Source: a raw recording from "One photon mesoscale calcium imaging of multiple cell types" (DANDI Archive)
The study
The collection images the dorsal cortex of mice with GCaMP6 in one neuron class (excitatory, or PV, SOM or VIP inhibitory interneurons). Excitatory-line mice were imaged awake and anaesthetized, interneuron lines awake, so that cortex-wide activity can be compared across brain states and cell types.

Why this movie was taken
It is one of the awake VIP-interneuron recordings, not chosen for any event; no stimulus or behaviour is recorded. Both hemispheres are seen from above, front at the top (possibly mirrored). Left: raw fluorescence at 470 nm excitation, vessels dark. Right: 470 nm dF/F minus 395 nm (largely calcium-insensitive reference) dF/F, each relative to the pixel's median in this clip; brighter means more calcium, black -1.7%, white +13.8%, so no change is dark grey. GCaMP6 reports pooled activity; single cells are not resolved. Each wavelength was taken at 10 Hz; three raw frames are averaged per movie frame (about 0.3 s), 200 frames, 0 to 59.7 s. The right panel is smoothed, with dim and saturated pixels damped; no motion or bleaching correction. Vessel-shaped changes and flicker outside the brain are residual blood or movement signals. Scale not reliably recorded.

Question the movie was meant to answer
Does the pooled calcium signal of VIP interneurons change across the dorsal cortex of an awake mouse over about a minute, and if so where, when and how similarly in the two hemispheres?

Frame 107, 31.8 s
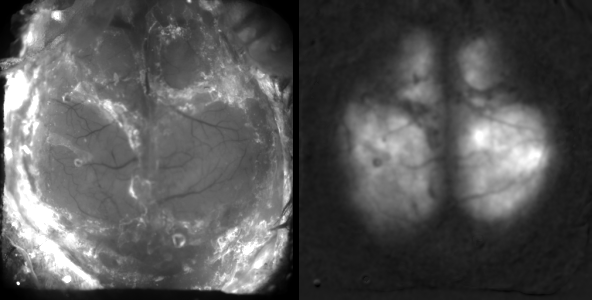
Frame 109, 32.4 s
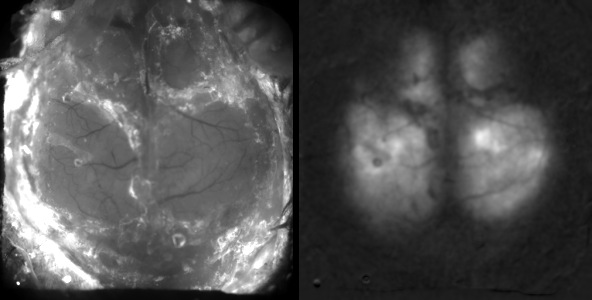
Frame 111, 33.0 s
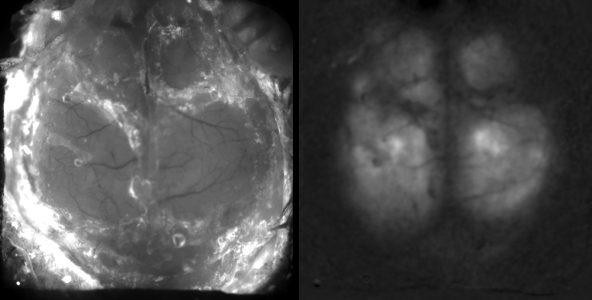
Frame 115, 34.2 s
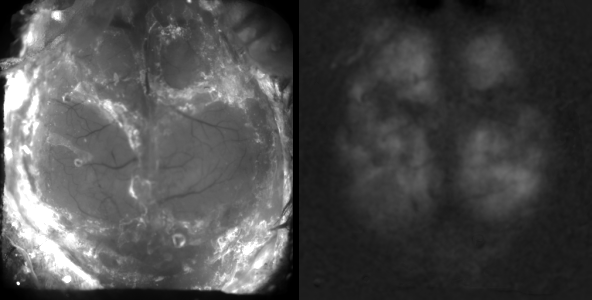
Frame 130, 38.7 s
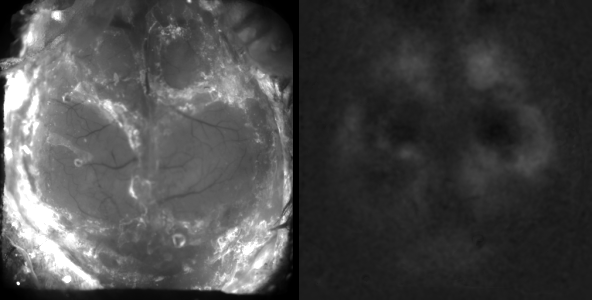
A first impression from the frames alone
The large event evolves from core to rim, and its core region then becomes the lowest. Frames: the medial core peaks near 30.3 s and the far lateral edge near 31.8 s. Posterior and posterolateral cortex remains raised at 34.2 to 35.7 s. By 37.5 to 39.0 s a dark centre lies at or just lateral to the former hotspot, with a bright crescent around it, and the mirrored low zones are broadest near 44.1 s. The notes treat the hotspot peak and the low zones as separate episodes; the sheets suggest one centre-to-surround sequence ending in an undershoot near the most driven site. Inference: VIP adaptation, delayed SOM inhibition, or recruitment spreading to neighbouring body representations. A delayed vascular response could also make a slow core undershoot, although the notes report low 470 nm signal with the reference near median at 44.1 s.

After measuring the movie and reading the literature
After a big event, front part fades first
After one large, movement-like burst of VIP-cell signal, the front part of the cortex behind the frontal areas faded before the back part on both sides, and on one side it then looked slightly dark; the signal did not clearly spread outward from a core, and how dark it looks depends on how the blood signal is removed.

What cannot be tested comes first: no behaviour, GFP-only mouse or separate blood measurement exists here, and the main movie holds one large event. Cause and mechanism are therefore inferred.

VIP signal across the cortex behind the frontal areas rises together near 27 s, peaks around 30 s and falls by 34 s; flicker outside the brain suggests movement. The first reader's frames are real. On the right the hotspot peaks at 30.3 s and the lateral edge at 31.8 s, also in unsaturated 470 nm; the left has no clean outward order. A dark spot then appears about 17 px from the right hotspot, and at 41-45.6 s the most driven sites are the lowest, unlike any pre-event window.

The best-supported core is a fading order. At matched amplitude, anterior sites keep less of the event than posterior sites in 2 of 2 hemispheres at reference weights 0, 1 and 2. Outward spread is weaker: the rise is near-simultaneous, though distance and front-back position are collinear, and distance keeps some weight on the right at weights 0-1.

The undershoot is narrower than claimed. It passes below the pre-event floor in 1 of 2 hemispheres and does not recover in the clip. Its relation to amplitude vanishes when the reference weight is doubled, and derived 395 nm falls up to 5%, mostly 0.6-0.9 s late, as blood would. Yet right-side 470 nm is itself low with 395 nm near baseline. Drive remains possible on the right.

VIP11 gives partial support: two equal-amplitude right hotspots separate, 0.8% vs 4.6%, but the matched-block difference disappears at weight 2 in both hemispheres and its baseline is only 3 s. SOM15 shows the reverse in 4 of 4 hemisphere-events. VIP13 and SLC02 have no comparable event.

Processing could contribute. Averaging to 0.3 s limits onset order; the 60 s excerpt hides recovery; the per-pixel median pushes very active pixels negative; the panel clips at -1.7%; damping leaks 470 nm into my derived 395 nm. The undamped 470 nm and the 9-26 s baseline still show the right-side low and front-first fading. Widefield pooling cannot tell somata from neuropil or depth.

Best reading, about 50%: regional offset of a movement- or arousal-like event, with blood residue shaping the dark zone. The nearest opened paper, PMC5883328, reports area-dependent positive-then-negative arousal effects in excitatory voltage. What is left is a VIP case in one to two mice, not found in a search limited to openly licensed papers; the record is silent.

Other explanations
1. Residual haemodynamics as the main cause of the dark zone and core-rim contrast (about 25%). For: large, mostly lagging 395 nm fall; amplitude-undershoot relation and core-rim contrast vanish at weight 2; VIP11 order vanishes at weight 2. A 470 nm oxygenation effect is not tested. Against: right 470 nm is low while derived 395 nm is near zero at 42-46 s; VIP09 front-first fading survives weight 2.
2. Drive-dependent VIP adaptation or delayed inhibition (about 15%). For: negative amplitude weight on the right and negative rho at weights 0-1. Against: not below the pre-event floor on the left; left amplitude weight is about zero or positive; equal-amplitude VIP11 hotspots differ. Delayed SOM inhibition untested: SOM15 is another mouse, its signal also goes low after events.
3. Outward recruitment or core-to-rim offset (about 7%). For: right peak order; distance weights at weights 0-1 and in VIP11 right. Against: near-simultaneous rise, no distance weight at weight 2 in VIP09.
4. Median baseline, clipping, damping or motion alone (about 3%). Against: present in undamped 470 nm, relative to 9-26 s, shift about 0.04 px.

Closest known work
Nearest: PMC5883328 (passages opened): widefield voltage imaging of excitatory neurons; arousal/running effects are area- and time-dependent, depolarisation then hyperpolarisation in limb motor cortex, V1 and auditory cortex, hyperpolarisation only in barrel cortex and LM. Same: regional positive-then-negative sequence. Differs: excitatory voltage with running speed measured; V1 is biphasic there, while here the posterior sector stays raised. Left as new: only the VIP calcium front-first offset, in 1-2 mice.
PMC10120783 (passages opened): Thy1-GCaMP6f locomotion; cortex-wide rise at onset, S1 largest in steady walk, drop below rest on motorized stopping, M2 raised after spontaneous stopping. Differs: peripheral nodes fall most on motorized stop; not VIP.
PMC9683790 (passages opened): VIP cells across dorsal cortex recruited by reinforcement, with arousal and running; decay differs by area (auditory 2.7 s, medial prefrontal 7.75 s). Differs: two-photon/photometry, no post-event map.
PMC12119086 (passages opened): GFP-only widefield/two-photon signals at locomotion, regionally heterogeneous; shows the blood confound.
PMC5030095, PMC5946730: abstracts in searches only; VIP activation by locomotion in V1.

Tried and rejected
- 'Location, not drive, sets the offset and depth' (my first reading): narrowed. The amplitude-matched test supports it for fading in VIP09, fails at weight 2 in VIP11, and does not separate drive from place for the right low zone.
- Pure radial spread: not supported at the rise; distance cannot be fully separated from front-back.
- Saturation as the cause of the right peak order: 470 nm agrees.
- Motion: about 0.04 px by then.
- Amplitude-undershoot relation as a law: weight-sensitive.
- First raw rho -0.82/-0.85 (amplitude vs minimum) discarded: amplitude tracks pre-event SD at 0.74/0.84, so any minimum would correlate.
- Cannot be run: GFP-only VIP mice, independent haemodynamic imaging, behaviour alignment, more large events per mouse, atlas registration.
- A check was a syntax error.

